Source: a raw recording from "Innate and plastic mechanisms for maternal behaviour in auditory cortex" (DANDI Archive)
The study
Isolated mouse pups emit ultrasonic distress calls, and virgin females can learn to retrieve them while co-housed with a mother and litter. The authors imaged calcium in excitatory or inhibitory auditory cortex neurons of female mice during tones, recorded pup calls and calls morphed in tempo, to ask how much call sensitivity is innate and how experience and oxytocin shape it.

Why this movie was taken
It samples a pup-experienced (co-housed) C57BL/6 virgin female during pup calls morphed faster or slower by changing the interval between syllables. Sound times are not stored. The session label includes "71b", listed as a prototypical call; its other numbers are not explained. One grey panel: in vivo two-photon imaging of left auditory cortex; a calcium indicator (type not recorded) in excitatory neurons brightens as calcium rises with firing. Raw frames 1208-1441 of 2020, at about 3.9 frames per s; clip 0 to 59.14 s. Centred running mean of 3 frames (0.8 s) and slight spatial smoothing blur fast changes; fixed contrast, gamma 0.85. No motion or bleaching correction. Scale not recorded; the view may be rotated or mirrored.

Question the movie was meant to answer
Do excitatory neurons change brightness while morphed calls are played, and if so which ones, when, and singly or together?

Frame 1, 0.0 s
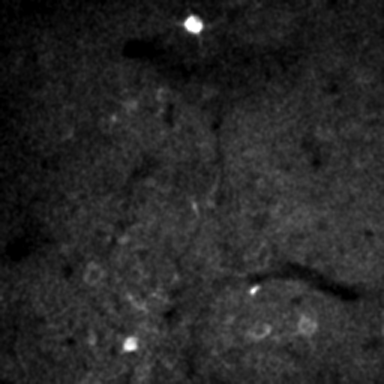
The excitatory neurons of this virgin female's auditory cortex sit in a dense mesh of dendrites and axons, crossed by blood vessels. When sound-driven input from thalamus and other cortical cells makes such a neuron fire, calcium enters through voltage-gated channels, binds the indicator and brightens the cell; pumps then clear it over a second or so, so a burst typically appears as a fast rise and slower fall. Local inhibition usually keeps responses sparse. Co-housing can reshape which call tempos drive these cells, and the morphed calls probe how far that tuning extends.

At this moment most of the population looks quiet: a few somata stand out weakly as rings, the cytoplasm holding indicator around a darker nucleus, against a dim haze of neuropil. Vessels, which lack indicator, form the dark branching and elongated gaps. Two compact cells are far brighter and filled across the nucleus, probably because they overexpress indicator or are unhealthy, though sustained high calcium is possible; a small bright body beside the curved vessel is harder to identify. A short bright streak in mid-tissue is probably a dendrite. One frame cannot separate resting brightness from firing, so this serves as the baseline against which any response must show.

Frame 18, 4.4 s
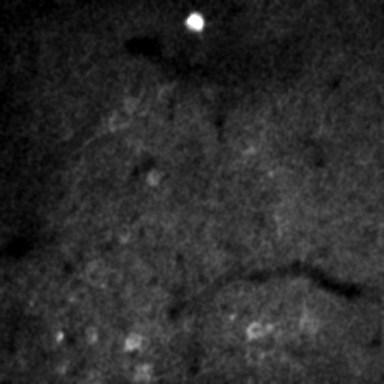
One neuron in the lower tissue probably finishes a burst of firing and clears its calcium: its soma falls from saturated at 0 s to moderate by about 1.5 s and keeps falling until about 2.5 s, at a pace that fits pumps and exchangers removing calcium. This weakens my earlier suggestion that it was simply overfilled or unhealthy; the upper bright cell, which stays saturated, still fits that description. Meanwhile a set of neurites around the right-hand soma beneath the curved vessel lights up between 1.0 and 2.0 s: bright spots beside the soma, long thin branches and a streak at the vessel's far end. Separate branches rising and fading in step could belong to one dendritic tree or axon carrying spikes. The small body beside the curved vessel fades over the same two seconds and stretches into a thin streak, so it was probably a piece of dendrite or axon.

By 4.4 s several lower somata stand out together, including a ring below the vessel, a compact body and another soma near the lower edge, while a cell by a mid-tissue vessel also brightens. A shared volley of input could do this, but the tissue jolts near 3 s and again near 4.5 s, by less than a tenth of a soma's width sideways and perhaps in depth too, so motion may contribute. No link to a call can be made.

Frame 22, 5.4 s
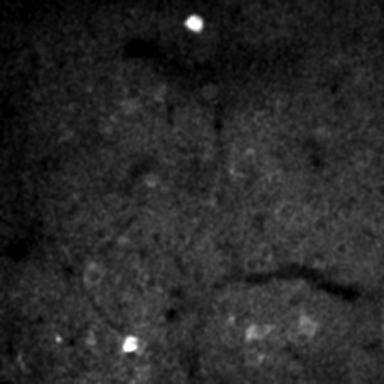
The compact neuron in the lower tissue is probably firing again: it climbs steadily from moderate back to saturated in about 0.7 s. The tissue jolts until about 4.9 s, but the cell is still saturated at 5.4 s, when the vessels and resting rings are back in register, so calcium entry explains it better than a new focal plane.

The change from a ring around a darker nucleus to a solid body happens in the same place, so this is one soma brightening until its nucleus no longer stands out. The dimmer rim along one side is a second neuron pressed against it, which also brightens, peaking near 4.9 s. My earlier reading of the first cell's fade as calcium clearance therefore holds.

Beneath the curved vessel the left soma of a neighbouring pair peaks near 4.9 s and a small body below it near 5.1 s, while a small bright body near the lower edge and the cell by the mid-tissue vessel peak slightly earlier and fade. The neuropil brightens and dims with them, which suggests a brief shared volley of input, although part of it overlaps the jolt.

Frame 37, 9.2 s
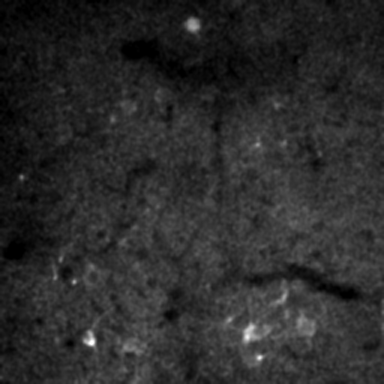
Several excitatory neurites and at least one soma beneath the curved vessel brighten together within the last half second, the best candidate so far for shared firing. The left soma of the pair turns bright along one side, a short dendrite- or axon-like streak appears by the vessel, and small bright spots emerge in mid-tissue. The surrounding neuropil brightens too, while vessels and resting rings stay in register. A volley of input could load somata and dendrites with calcium at this speed, but no call time is known.

Before this, the lower compact neuron falls to half its peak by about 6.7 s and to a faint patch by about 8.5 s. The upper bright cell begins to fade at about 6 s and takes some 4 s, so it is not permanently saturated as I suggested. With the tissue steady, these are probably two cells clearing calcium at their own pace after firing. Meanwhile a soma to the lower neuron's left brightens by about 7.2 s, dips, and brightens again by 9.2 s with a thin process, which fits two bursts close together; the left soma of the pair also rises briefly near 7.4 s. Neurites farther left flicker on and off, probably through brief activity.

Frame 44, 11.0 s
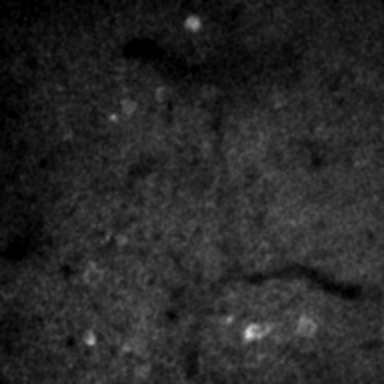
The fine neurites that lit up together now lose their calcium together, as expected after a shared volley. The streak by the curved vessel, the mid-tissue spots, the processes around the small vessel farther left and the spot near the lower edge hold until 9.7 s, largely fade by 10.2 s and are nearly gone by 10.5 s. In mouse visual cortex, calcium signals rise and decay faster in dendrites than in somata [PMC6974354], and the somata here do outlast the processes. Vessels and resting rings stay in register while this happens, so a depth shift is not needed to explain it; the tissue jolts slightly only at about 11 s.

The left soma of the pair keeps rising until about 10.0 s and then dims gradually until a darker nucleus shows inside its bright cytoplasm, as calcium clearance would produce. The soma to the lower neuron's left falls to about half by 10.8 s. The right neighbour of the pair changes little. Below the large upper vessel, a small body beside a resting soma stands out more by 11.0 s, probably through weak activity.

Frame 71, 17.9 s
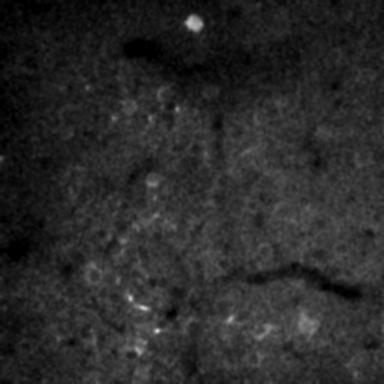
A second group of neurites lights up by 17.9 s, but one of them was already active, so this is not a clean onset of shared firing. A curved dendrite or axon left of the small vessel appears by 15.1 s, peaks near 16.4 s, fades by about 17.2 s and then brightens again, in segments, as spots emerge below it and under the large upper vessel and a soma brightens by the mid-tissue vessel. The neuropil and the upper bright cell rise at the same time. Vessels and resting rings stay in register, so a volley reaching these processes is a better explanation than a new focal plane. Around 16.9 s the branches and spots around the right soma of the pair and at the curved vessel's far end also light up briefly, repeating the set seen near 1.5 s.

Before this, after a slight jolt until about 12 s, the left soma of the pair dims to a thin crescent by about 14 s, with a small rebound near 15 s; calcium clearance fits the pace. Its right neighbour stays visible. A ring-shaped soma right of the vertical vessel rises at about 13 s, peaks at 13.8 s and fades by about 15 s while the tissue is steady, probably one cell firing alone.

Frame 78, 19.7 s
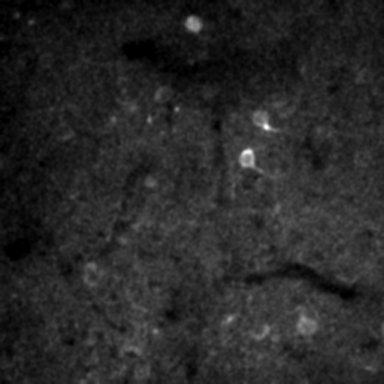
The lower of two neighbouring neurons right of the vertical vessel gives strong evidence of an excitatory cell firing. Its soma is a faint ring at 18.9 s, clearer at 19.2 s and very bright by 19.5 to 19.7 s, keeping its shape and place while most of the tissue hardly changes. Calcium entering during a burst would brighten the cytoplasm around the nucleus this way, with the rise smeared by frame averaging; a thin process, probably a proximal dendrite or axon, brightens with it. The same soma was the ring that rose more weakly at 13.8 s, so it has probably fired twice.

The upper neighbour leads slightly. Its bright spot and short process appear by 18.9 s and peak near 19.5 s, while its soma strengthens more slowly from 19.2 s. A process brightening before its soma could mean local dendritic input, or simply faster calcium dynamics in a thin structure. The left-hand neurites and the mid-tissue soma fade meanwhile, as calcium clearance predicts, with the vessels in register. Two neighbours firing within half a second could reflect shared input, but no call time can confirm it.

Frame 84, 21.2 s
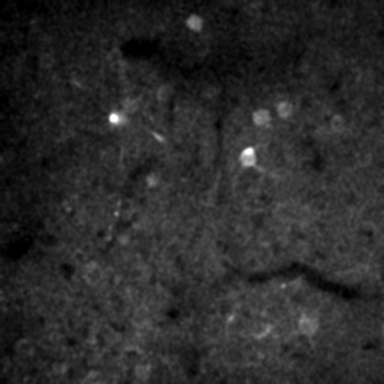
Three neighbouring excitatory neurons right of the vertical vessel become bright in close succession, probably a small group driven by shared input. A third soma emerges beside the upper cell at 20.0 s; the two strengthen together to a peak near 20.7 s and are dimming by 21.2 s, a rise of less than a second that fits a burst followed by calcium clearance. The upper cell's bright process fades by 20.5 s, while its soma is still rising and its ring fills in without moving, so the process probably cleared its calcium first.

The lower neuron stays bright throughout and becomes a filled body with a brighter cap in the same place. Continued firing could hold its calcium up, and it reaches the limit of the display, which hides the nucleus. Vessels and resting cells stay in register, so I see no need for a change of depth.

On the left, a compact body goes from a faint spot to saturation between 20.5 and 21.0 s without moving, and a separate streak pointing toward it emerges at the same time. This is probably another neuron loading with calcium, the streak being one of its dendrites.

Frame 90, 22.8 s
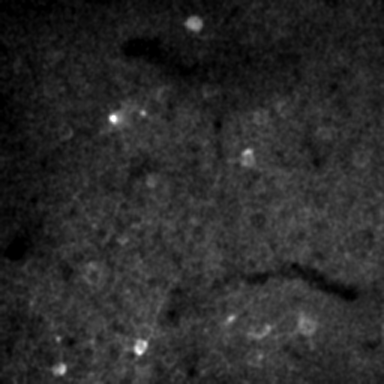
The lower neuron right of the vertical vessel is clearing calcium after a burst. Its soma stays bright until about 21.8 s, then dims steadily to about half by 22.8 s, keeping its bright cap and position. Its thin process fades earlier, by 22.0 s, as faster dendritic clearance would predict. The two upper neighbours fade over the same period, after an earlier peak, and the left-hand streak vanishes by 22.5 s while the compact body it points to stays saturated until about 22 s and only then begins to fall. Vessels and resting rings stay in register, so these fades are better read as separate clearances than as defocus.

Meanwhile a different group brightens. A small body near the lower edge, beneath the curved vessel, peaks around 22.0 s and then fades. A soma farther left appears by 22.3 s and peaks near 22.8 s. Between them, the right-hand one of two neurons pressed together goes from barely visible to near saturation between 22.3 and 22.8 s, with a faint process rising from it. It was the dim rim of the compact lower neuron near 5 s, so the two are separate cells that fire at different times. Staggered firing explains this sequence.

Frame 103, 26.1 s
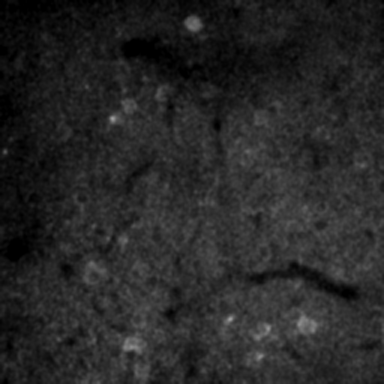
Several neurons finish clearing calcium while others take over, in tissue that stays steady. The neuron right of the vertical vessel fades smoothly, roughly halving again by about 24.3 s and becoming barely visible by 26.1 s, as expected after a burst. The compact body on the upper left dims steadily too, falling to half its peak by about 23.6 s, while its ring-shaped neighbour hardly changes.

Near the lower edge, the two neurons pressed together fire in turn. The right-hand one fades from its peak at about 23 s to half by 24.1 s, as its left-hand neighbour, the compact neuron that was bright at 5 s, rises to a more modest peak near 25.3 s. What looks like one filled body turning into a broad, notched ring is this handover between adjacent cells.

A soma farther left fades by 23.8 s, and a separate streak nearby lights up for about a second, peaking at 24.3 s, probably a dendrite or axon. A small body beneath the curved vessel brightens again from 23.6 to 25.9 s. Two bright spots beside a narrow capillary left of the vertical vessel also fade; the capillary itself stays in view, which argues against a change of focal depth.

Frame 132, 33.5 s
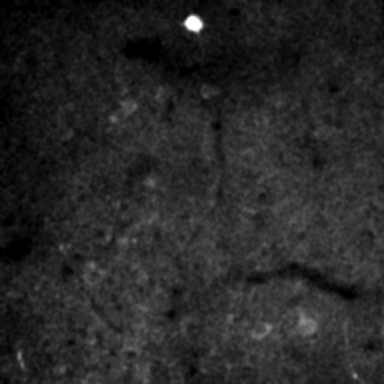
Two excitatory neurons beside the vertical vessel fire close together, a convincing near-paired response. A soma beneath the large upper vessel and the upper neuron of the earlier trio right of the vertical vessel both rise from about 27.5 s and peak near 28.4 s while the tissue stays in register. Both were faint rings in the same places beforehand, so calcium entry explains this better than new cells entering focus. The right cell, with the same bright process as before, is nearly back to baseline by 29.7 s; the other fades over several seconds to a faint ring, suggesting a longer burst or slower clearance. Shared input is possible, but no call time is known.

The upper compact cell jumps back to saturation between 26.1 and 27.4 s, just when the vessels and resting rings match their usual pattern best, so it is probably an active neuron with large, slow calcium rises. From 29.7 to 32 s, peaking near 30.5 s, the spots and long branches around the right soma of the pair and the curved vessel's far end light up and fade. The same set appeared near 1.5 and 16.9 s. Branches of one cortical neuron usually share calcium events [PMC6974354], so they may belong to one cell or axon firing repeatedly. A lower-left soma peaks at 32.3 s and a mid-tissue soma at 32.8 s, both dimming by 33.5 s.

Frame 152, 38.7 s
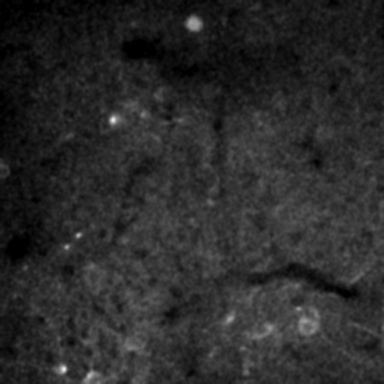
Several scattered neurons and neurites brighten together at the end of a quiet stretch, probably a shared volley of input. By 38.7 s the compact body on the upper left, faint in the same place for the previous 5 s, is near saturation, two bodies near the lower-left edge are bright, and the neuropil rises with them. The familiar branches and spots around the right soma of the pair and the curved vessel's far end light up again; these are what seem to form a second ring above the soma. A bright thin process also crosses the short capillary beneath the large upper vessel and alters its outline locally, while the wider vessel pattern stays in register. Two small left-hand spots, strung like swellings on an axon, were already present at 37.9 s, so the onset is not fully shared.

A clear single-cell event comes earlier: the upper neuron of the trio right of the vertical vessel rises from 36.4 s, peaks at 37.1 s and is nearly gone by 37.9 s while its neighbours stay dark. This is its third event after 20.7 and 28.4 s, each probably a brief burst followed by clearance.

A lower-left streak flashes at 34.1 s, as at 24.3 s. The upper compact cell dims over about 5 s, in steps, as a slow calcium decline would.

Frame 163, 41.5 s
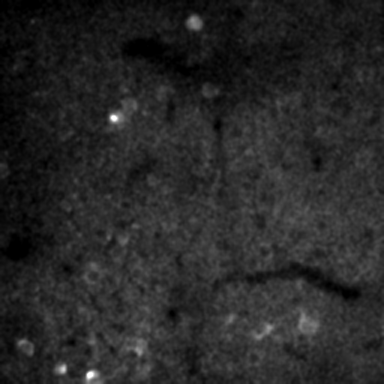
One excitatory neuron near the lower edge, left of the curved vessel, fires a strong burst. It is the right-hand one of the two neurons pressed together, which also fired at about 23 s. Its soma goes from a faint patch at 38.7 s to near saturation at 39.2 s, and several thin dendrites light up around it. These processes weaken by 39.7 s and are essentially gone by 39.9 s, while the soma falls to half by about 40.5 s and to a faint ring by 41.5 s, the order expected if thin dendrites clear calcium faster. Vessels and resting somata stay in register, so a depth shift is an unlikely cause.

The volley near 39 s is followed by a second one. As that cell decays, three other somata emerge by 40.5 s, two rings in the lower left and one beneath the large upper vessel; they peak together near 40.7 s and dim by 41.5 s, and the neuropil brightens and fades with them. The bright body at the lower edge brightens near 38.9 s, fades, and brightens again at 41.0 s, taking part in both. Shared input could drive such a widely spaced group twice within two seconds, but no call time is known.

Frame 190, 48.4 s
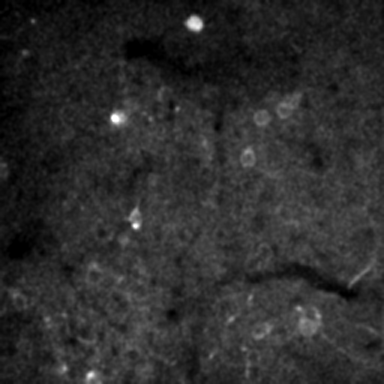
Excitatory neurons across the tissue become active together by 48.4 s after a quieter stretch, the widest group so far. A teardrop soma in mid-tissue with a tapering dendrite leads, rising from 47.1 s and peaking near 47.9 s. The three somata of the trio right of the vertical vessel follow from about 47.6 s, with lower-left bodies and the recurring branches around the right soma of the pair and the curved vessel's far end. The neuropil rises too, while vessels and resting rings stay in register, so this is better explained by input loading many cells with calcium than by a return to a focal depth.

Population rises also came near 9.5, 18, 28 and 39 s. That spacing near 10 s might reflect repeated sounds, but others near 4.6, 21.5 and 40.5 s do not fit it, so this is only a guess without sound times.

Earlier, the lower-left cells fade by 42.5 to 43.8 s. Near 45 s the upper compact cell, the left compact body with its streak, a body beside the curved vessel and the curved neurite left of the small vessel all rise within a second, during a slight sideways movement. The two compact bodies stay bright long after it ends, so they probably fired; they more often rise separately.

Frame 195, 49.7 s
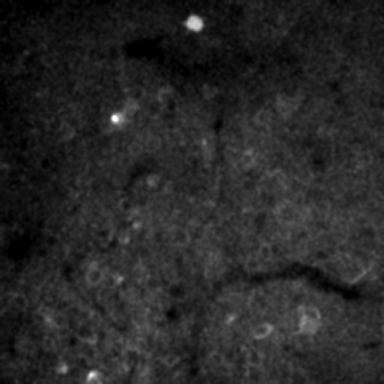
The widespread group of excitatory neurons clears its calcium within about a second. The somata right of the vertical vessel are brightest near 48.6 s, fall to half by about 49.3 s and are almost gone by 49.7 s; the lower one fades in place, its bright cap lasting longest. The teardrop neuron, first to rise, is also first to lose its body and tapering dendrite, leaving a spot that fades next. The mid-tissue capillary and the vertical vessel remain visible throughout and resting rings keep their shape, so shared firing followed by clearance explains this better than a change of depth.

The peaks are slightly staggered: a short process beside the vertical vessel, the lower-left bodies and neurites and the branches around the curved vessel's far end are strongest around 48.6 to 48.9 s, about a second after the teardrop. Activity spreading through connected cells, or cells answering different moments of the same input, could give this order. The neuropil peaks at 48.6 s and falls with them. The left soma of the pair stays a faint crescent and takes no part, so the volley recruits only a subset of cells.

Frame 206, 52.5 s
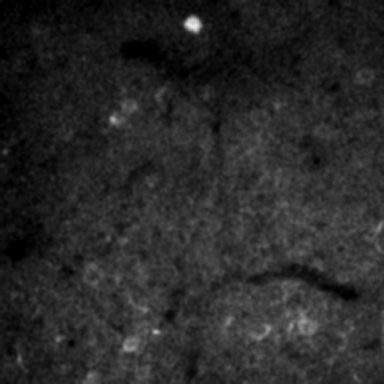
One excitatory neuron near the lower edge, left of the curved vessel, is active at the end of this interval, weakly compared with earlier bursts. Its soma is barely distinct until 51.5 s, emerges by 52.0 s and is a clear ring by 52.5 s, with a small bright spot and a thin process nearby. It is the left-hand one of the two neurons pressed together, the cell that was bright near 5 s, not the right-hand one that burst at 39.2 s. The spot and process are probably the ones that lit up near 18 s. The neuropil rises slightly too, a faint ring emerges at the far right beyond the large upper vessel, and neurites appear beyond the curved vessel, so a small shared input is possible.

Beforehand the remaining activity decays: the branches above the right soma of the pair fade by about 50.7 s, and the left compact body dims gradually while its ring-shaped neighbour persists, as calcium decline in one cell would look. The lower-edge body rises again near 50.9 s. A lower-left neurite brightens by 51.2 s and fades by 52.5 s, in the place where it flashed at 24.3 and 34.1 s, so the same process is probably active again. The upper compact cell also brightens again near 51 s, then declines.

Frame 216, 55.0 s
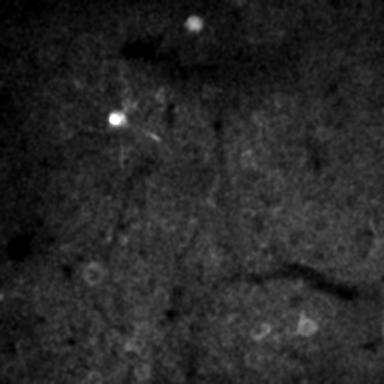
The compact neuron on the left starts a strong burst. Its body is a faint spot until 54.3 s, brightens by 54.5 s and is saturated by 55.0 s without shifting position, as calcium entry would produce. A streak to its lower right appears alongside it, and a fainter process below shows by 55.0 s. The streak points back toward the body, so it is probably one of its dendrites loading with calcium; it also accompanied this body's rises near 20.5, 39 and 45 s. The same pairing at four separate times, with vessels and resting cells in register, fits one cell firing repeatedly far better than one focal depth returning.

Other cells do not follow it. The upper compact cell keeps dimming, continuing a decline that began near 51 s. The glare of the saturated soma makes its ring-shaped neighbour harder to see, and the mid-tissue capillary stays in place.

The lower-edge neuron peaks at 52.5 s, falls to half by about 53.3 s and does not build further, so that event was brief, weak activity rather than a strong burst.

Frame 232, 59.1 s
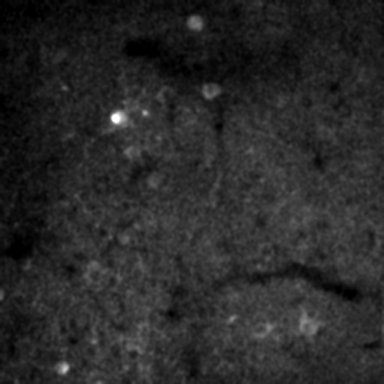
Excitatory neurites beneath the curved vessel carry a brief burst of activity. Long branching processes and spots around the right soma of the pair and the vessel's far end rise from 56.3 s, peak at 57.1 s and are gone by 57.9 s, while that soma and the vessels change little. The same set lit up near 1.5, 16.9, 30.5, 38.9 and 48.7 s, so the same dendrites or axons have probably fired repeatedly; the steady soma suggests that they belong to another cell.

The left compact neuron stays saturated for about 4 s, while its presumed dendrite fades between 56.3 and 57.9 s. Sustained firing or slow somatic clearance could explain this, but saturation hides any decay. The lower neuron of the trio right of the vertical vessel shows a weak event near 55.6 s.

Other cells follow in a stagger: the soma beneath the large upper vessel peaks near 58.4 s, as it did at 28.4 s, a ring below the compact neuron shows at 58.4 s and weakens, and a lower-left body is bright by 59.1 s. The neuropil rises with them and the vessels stay in register, so this is probably another population event. It loosely fits my guessed 10 s spacing, but without sound times no call response can be established.

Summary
Excitatory auditory cortex neurons admit calcium when they fire, brightening the indicator; pumps then clear it, usually faster in thin dendrites than in somata [PMC6974354]. Sound responses in auditory cortex are typically sparse, with under 5% of neurons strongly driven at any instant in awake rats [PMC2214813]. Here too most cells stay dim, and a small set of cells and neurites flares repeatedly, typically rising within about a second and then fading, usually to half within one to two seconds.

Three neighbours right of the vertical vessel brighten at 19 to 22 s; the upper one fires again at 28.4 s, paired with a cell beneath the large vessel, and alone at 37.1 s. Two neurons pressed together near the lower edge fire separately: the left at 5 s, the right at 23 and 39.2 s. At 39.2 s the right cell's fine processes fade within a second and its soma over about two, the clearest burst-like sequence. The left compact neuron rises near 20.5, 39, 45 and 55 s. The widest group peaks at 48.6 s and is largely gone by 49.7 s.

Tissue motion is small. Jolts of less than a tenth of a soma's width come near 3, 4.5 and 11.5 s. At other times vessels and resting cells stay in register, so most of these events are probably activity; a very small depth change cannot be excluded.

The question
The movie answers this partly. Excitatory neurons do change brightness during the session, some singly (the upper trio cell at 37.1 s), some in small groups (28.4 s), and some in wider volleys with the neuropil, near 9.5, 39 and 48.6 s. Because sound times are missing, none of these events can be assigned to a call or tempo, and a response to morphed calls is neither shown nor excluded.

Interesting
First, population rises recur near 9.5, 18, 28, 39, 48.6 and 59 s. Sound-evoked firing could pace them. My confidence is low: other rises near 4.6, 21.5 and 40.5 s break the rhythm, a spacing near 10 s is only weakly stronger than chance, and another recording from this mouse with the same kind of sounds does not clearly show it. Sound logs and body-movement video would test it.

Second, the upper and left compact cells jump to saturation and decline over several seconds, mostly at different times, and do so in other recordings from this mouse. The left one brings the same streak with it each time. They are probably unusually active neurons, not focus artefacts, though overexpressed indicator could slow and enlarge their signals. A depth stack and a calcium-independent red marker would help.

Third, the same neurites around the curved vessel's far end light up near 1.5, 16.9, 30.5, 38.9, 48.7 and 57.1 s while the soma among them changes little. They could be one dendritic tree or axon of a cell outside the plane. Fast volumetric imaging with sparse labelling could trace the parent cell.

